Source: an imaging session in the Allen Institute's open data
# After each picture, the visual cortex of a still mouse pauses and then fires again

A picture appears for a quarter of a second and the screen returns to grey. In the primary visual cortex of this mouse, most neurons reached their peak only after the picture had gone. The population fell quiet together and then, 365 ms into the blank, rebounded. Seven cells in ten took part, from just under the surface to the deepest level recorded.

The rebound vanished whenever the mouse ran, which makes it look like a sign of an idling brain. Yet the swing was larger while the animal was doing its task, and the rebound carried the identity of the picture just shown. This account describes that second beat and the columnar circuit it passes through. All measurements come from one session in one mouse; other work and guesses are marked as such.

## The circuit and the experiment

Primary visual cortex receives signals from the eye through the thalamus. Thalamic axons end most densely in layer 4, which drives layers 2 and 3 above it, and these in turn drive layer 5 below. The deep layers project back to the thalamus. This loop can relay signals steadily or fall into rhythmic bursts, depending on the animal's state.

The mouse, a six-month-old female, expressed the fast calcium indicator jGCaMP8s in excitatory and inhibitory neurons alike, tethered to ribosomes to keep it in the cell bodies. A two-photon microscope followed 3,147 neurons in a column 400 µm wide, at eight nominal depths from 40 to 304 µm, 10.7 times a second. Activity is given as fractional brightening (ΔF/F) or as firing inferred from it. Because the flashes slid against the microscope's clock, average timings are finer than a single frame.

The animal was at the training stage in which natural photographs replace gratings. For an hour, one of eight images flashed for 250 ms every 750 ms, repeating until it was swapped for another. Licking after a swap earned water. Five minutes of grey screen came before and after, and a 30-second film shown ten times closed the session.

The mouse understood the rule but worked in spells. She detected 73 of 312 changes (20 more came with free water) and licked at only 1 of 42 sham changes. During the first six minutes and again from minute 29 to 46 she caught 53% of changes; at other times, 7%. She sat still for 77% of flashes and ran for 12%, typically at only 5 cm/s.

## The column pauses and rebounds as one

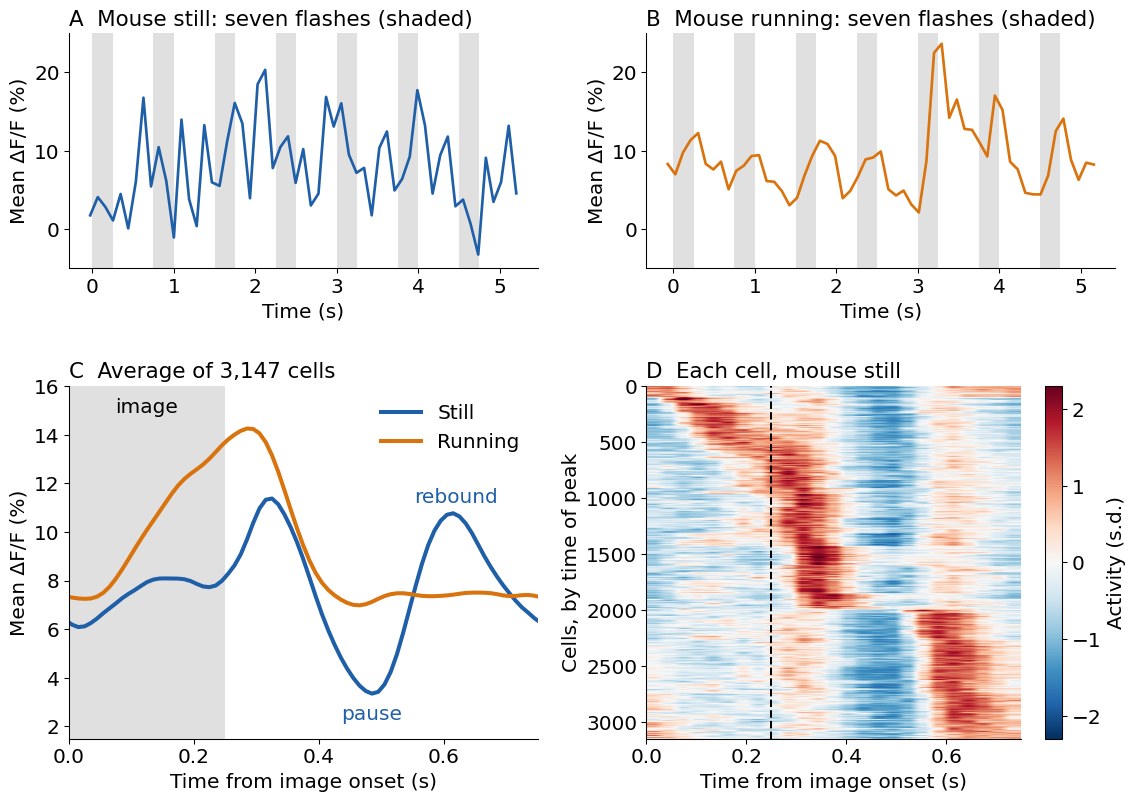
In the still mouse, a repeated image raised average activity only slightly while it was on the screen (panel C). The population peaked at 11.4% ΔF/F 325 ms after image onset, just after the image disappeared. It dropped to 3.3% at 485 ms and climbed back to 10.8% at 615 ms. The two peaks lie 290 ms apart, equivalent to one cycle at about 3.4 Hz. In strong stretches the rhythm shows without averaging over flashes (panel A), unlike during running (panel B).

The rise from pause to rebound was significant in 71% of cells, against fewer than 0.1% when flash times were scrambled. Only 20% of cells were brightest during the image, though 37% peaked then in inferred firing, which lags less. Another 43% were brightest just after it ended, 36% in the rebound, and almost none in the pause (panel D, where cells are ordered by one half of the trials and drawn from the other). The rebound belongs to the cell bodies: it was twice as large there as in the surrounding tissue, and 63% of cells kept it when the surrounding signal was subtracted in full.

The pause is the larger departure from rest. Late in the task, inferred firing in the pause was 44% of its level on the steady grey screen that followed, and in the rebound 124%. Over a whole cycle, repeated images evoked no more firing than a blank screen. They mainly rearranged its timing. Fluctuations in the rhythm's frequency band were about ten times weaker in power on steady grey.

The image's disappearance sets the clock. About one flash in six ran a screen refresh short or long, and the rebound rose 33 ms later after 267 ms flashes than after 233 ms ones, matching the difference in their length.

Other work has described visually evoked 3–5 Hz oscillations in this area (Einstein and colleagues, 2017) and tied such rhythms to the loop between thalamus and cortex (Nestvogel and McCormick, 2022). The probable mechanism is that the volley at image offset recruits inhibition, and thalamic cells fire a burst when that inhibition wears off. The thalamus was not recorded here. Because every blank lasted about half a second, some of the rebound could also reflect anticipation of the next image. Inhibitory VIP cells are known to ramp up between familiar images (Garrett and colleagues, 2020), but they are far too few to make up an event involving most of the column.

## Movement switches the rebound off

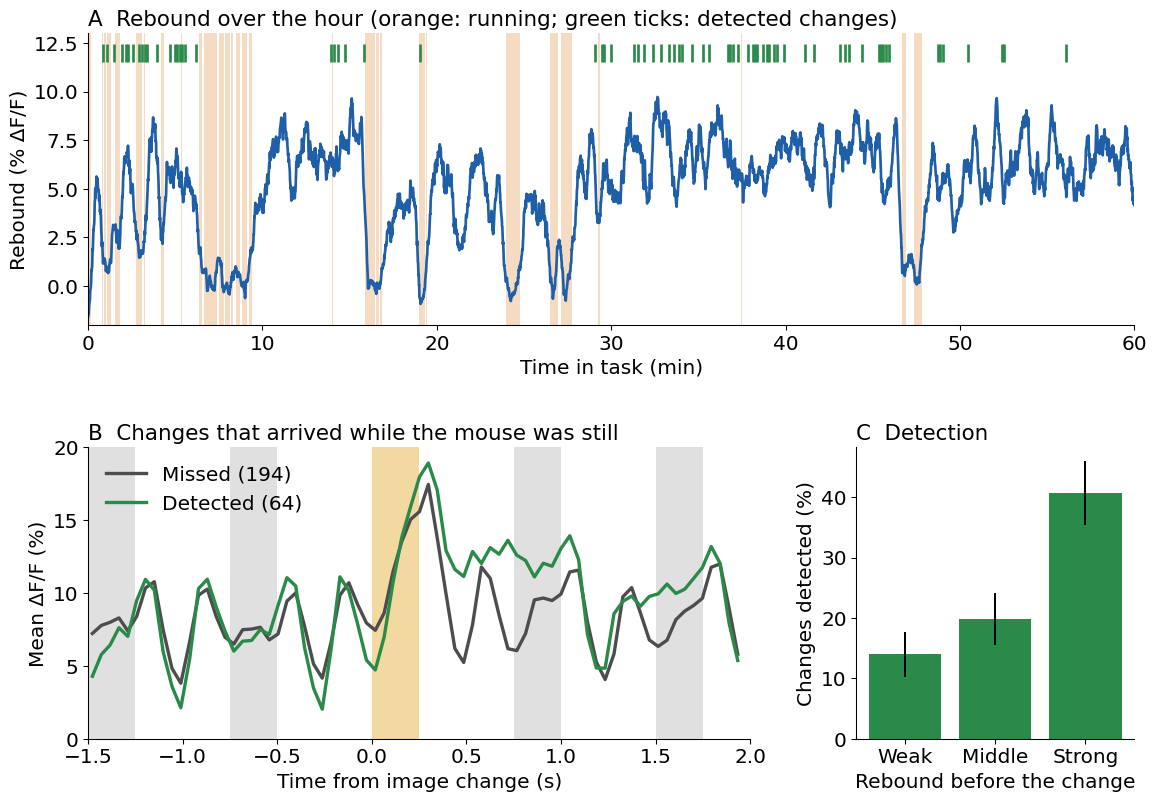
The rebound, measured on single flashes as the rise from the pause, averaged 6.4% ΔF/F in the still mouse and 0.3% during running. Every sustained bout of running erased it, early or late in the hour (panel A), and even fidgets of 0.2–0.5 cm/s left only 2.2%. Running did not weaken the visual response: firing during the image rose by 67%. The column changed from two beats per flash to one larger response.

The switch was quick. After the mouse stopped, the rebound was about a third of its usual size in the first three seconds, three quarters in the next three, and essentially whole after 12 seconds. A single act could cancel it too. When the mouse licked at a change, the pause failed to appear and the rebound on that flash was 1.0%, against 5.8% on missed changes (panel B). Most of it had returned two flashes later. Unrewarded licks also cut it, to 2.4%.

Movement is known to be accompanied by the release of acetylcholine and noradrenaline, which depolarise thalamic cells and take them out of their bursting mode. That would explain both the larger image response and the lost rebound, although neither transmitter was measured.

## A deep pause goes with working at the task

If the rhythm marked disengagement, it should have been strongest before missed changes. The opposite held. Among 258 changes that arrived while the mouse was still, the rebound over the preceding three flashes averaged 7.9% before detections and 5.8% before misses. The mouse caught 14% of changes after the weakest third of rebounds, 20% after the middle third and 41% after the strongest (panel C). None of 1,000 random time shifts between brain and behaviour gave so strong a link. The difference lay in the pause, which sank to 2.6% before detections and 4.4% before misses; the peak that followed was alike (10.6% and 10.3%).

Much of this reflects slow changes of state. The rebound averaged 7.4% in the two working spells and 5.8% outside them. Within the working spells alone, it did not differ reliably between detections and misses (8.0% against 7.3%, p = 0.22). Allowing for local success rate, image, and recent licking and movement roughly halved the link and left it statistically uncertain. A deep pause therefore seems to mark still, task-ready waiting, with no evidence that it aids detection. Pupil size was unavailable, so arousal cannot be separated from attention.

Misses were rarely failures of this cortex to see. The population's response identified the new image on all 239 missed changes, each judged by a readout trained on other trials. It also marked 86% of missed changes and 96% of detected ones as changes, while mistaking only 4% of the preceding repeats. The onset response was about a fifth larger before a lick, but the information was present either way. Whether it was used was probably decided downstream.

## The rebound carries a blurred copy of the image

Firing inferred from a single frame of the rebound identified which of the eight images had just been shown on 80% of flashes, where chance is 12.5%. In the pause, 135 ms earlier, it managed 48%. About half of all cells (49%) had image-dependent activity in the rebound.

The dip is in firing only: the slower calcium signal identified the image on over 99% of flashes at both moments. But lingering calcium cannot be the whole explanation, because in 30% of cells the fresh rise out of the pause itself depended on the image. Going from the weakest to the strongest third of rebounds, accuracy from firing fell from 59% to 39% in the pause and rose from 67% to 89% in the rebound.

The trace does not need the rhythm. During running, firing identified the image on 72% of flashes at both moments; equally few still flashes gave 34% in the pause and 63% in the rebound. The pause thus interrupts a lingering signal, and the rebound restores it without improving on it.

The copy is imperfect. The patterns of active cells evoked by two different images correlated at only 0.18 during the image, but at 0.58 in the rebound, so much of the rebound is common to all pictures. Among cells selective at both times, 38% preferred the same image in each, compared with about 70% when either response was simply measured twice. A plausible guess is that a broad, unselective volley reaches the column and fires most easily those cells that the last image left most excitable. Nothing here shows that the mouse uses this as a memory.

## A thin band responds first and reports the image's end

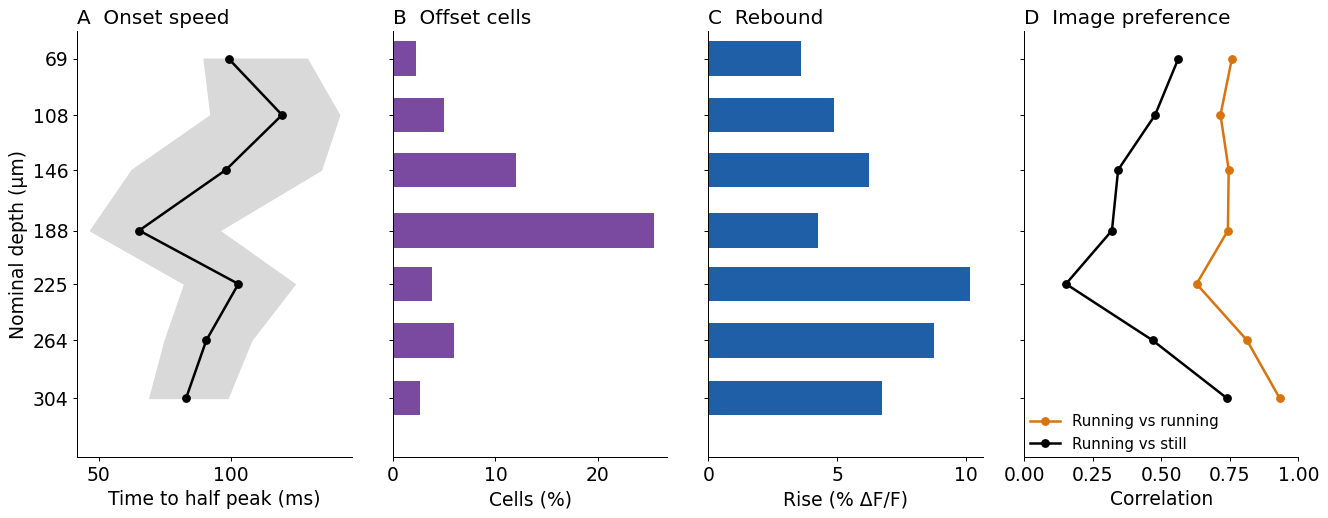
Planes only about 40 µm apart behaved very differently. (The figure omits the top plane, which held just 69 cells.) Responsive cells at 188 µm reached half their peak in a median of 65 ms. Those at 146 µm, imaged at the same instant, took 98 ms; those at 108 µm took 119 ms and those at 225 µm, 103 ms (panel A). The two deepest planes came second, at 90 ms or less. The band's lead held among cells with responses of similar size.

The same band signalled disappearance. At 188 µm, 26% of cells jumped by more than 20% ΔF/F when a particular image turned off, against 5% at 108 µm and 4% at 225 µm (panel B). The rebound had another profile: it was modest at 188 µm (4.2%) and largest just beneath, at 225 µm (10.1%; panel C). It rose almost simultaneously in the four lower planes and reached the top three about 20 ms later.

The two deepest planes held larger cell bodies, nearly 13 µm across compared with under 11 µm in the middle planes, and these cells were the most dependable. Between 60% and 66% were strongly driven by their best image, against about 20% at 69 and 108 µm. The firing of 300 cells at 304 µm identified the image on 96% of flashes; the same number from any plane between 69 and 225 µm managed 76–85%.

Small, fast cells that follow both onset and offset suggest direct thalamic input, and large cells below them suggest layer 5. On that reading the column spans more layers than its nominal depths imply, since layer 4 usually lies well below 188 µm. The depths may be underestimates, or the cortex may be thin under the window. Without histology the layer names remain a guess, although the functional banding is clear.

## Repetition halves the onset response and spares the rest

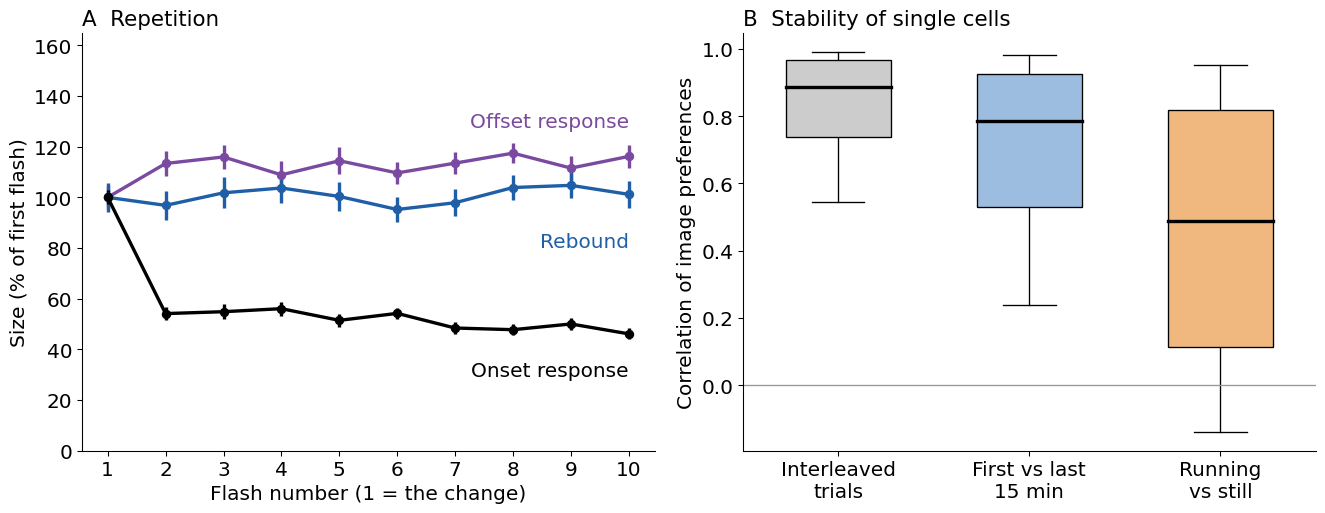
A changed image evoked 2.1 times the onset firing of a well-repeated one in the still mouse, with licking trials excluded. Almost all the loss came in one step: the second flash gave 54% of the first, and the tenth 46% (panel A). The ratio was 1.7 in the fast band and about 2.4 in the three planes above it, but 1.7–2.2 in those below, so adaptation may build on the way up without growing at every stage. Such adaptation is standard in this task, and depression of recently used synapses has been proposed as the memory that makes a change stand out (Hu and colleagues, 2021).

Less expected is that the later parts of the response did not follow. In cells with strong offset responses, those responses were about a fifth larger on late repeats than on the change. The rebound was unaltered, at 6.2% after a change and 6.4% after late repeats. It therefore does not scale with the cortical volley at image onset, which fits its being timed from the offset. Offset cells may gain because their neighbours, once adapted, recruit less inhibition.

Nothing wore out over the hour. In the still mouse, onset responses to both changes and repeats were about 15% larger in the last ten minutes than in the first, a rise too close to the drift in overall brightness to interpret. Away from bouts of running, the rebound was 6.9% at the start and 6.7% at the end. Days of exposure to a stimulus are known to strengthen similar oscillations (Gao and colleagues, 2021), but this hour, with images she may already have known, added nothing measurable.

## Sparse cells keep their preferences over time, less so across states

Most neurons (79%) distinguished among the images, and the typical selective cell fired 3.1 times as much to its favourite as to the others. Large calcium transients, probably bursts of spikes, were rare. The median cell produced about five a minute, typically reaching 120% ΔF/F and falling by half in about a tenth of a second. The busiest fifth of cells produced 47% of them. A repeated flash drew such a transient from 4% of cells and a change from 6%. Even its favourite image drew one from the typical selective cell on only 8% of flashes. Pooled, these unreliable cells identified the image on 99% of flashes.

Preferences drifted a little (panel B). Among 1,772 selective cells, a cell's responses to the eight images correlated at a median of 0.79 between the first and last quarter hours, compared with 0.89 between interleaved trials. A readout fixed in the first quarter was still 97% correct in the last.

Running disturbed preferences far more than time did. The correlation between running and stillness was 0.49, whereas equally scattered stretches of stillness gave 0.89. The effect peaked at 225 µm, the plane with the largest rebound. There, two separate sets of running trials agreed with each other at 0.63 but with stillness at only 0.15; at 304 µm the figures were 0.93 and 0.74 (panel D of the depth figure). The most responsive tenth of cells changed little (0.83), and a readout trained on stillness remained 99% correct during running.

The column thus seems to hold a small stable core amid many cells whose tuning depends on state. Running may uncover weak inputs that inhibition otherwise hides. A shift of gaze or pupil during running could also alter what each cell sees, and cannot be excluded.

## The film drove the cortex hardest at first, and the mouse later sprinted

The closing film drove repeatable responses in 84% of cells. The first showing evoked about 1.5 times the firing of later ones, and the next nine were nearly equal. This echoes the one-step adaptation to images on a scale of tens of seconds, though arousal may contribute, since the mouse began walking as the film started.

She had not exceeded 18 cm/s in the preceding 70 minutes. From the fourth showing onward she sprinted in the opening seconds of every repeat, and each time she started earlier. She passed 30 cm/s at 5.7 seconds into the fourth showing and at 1.0 second into the tenth. The sprints also faded, from 69 cm/s and five seconds on the fourth showing to 35 cm/s and half a second on the tenth. Cortical firing in that part of the film was only about 12% higher on the six fastest showings than on the second and third, when she merely walked. She may have come to anticipate a scene while tiring or growing used to it; seven sprints cannot settle this.

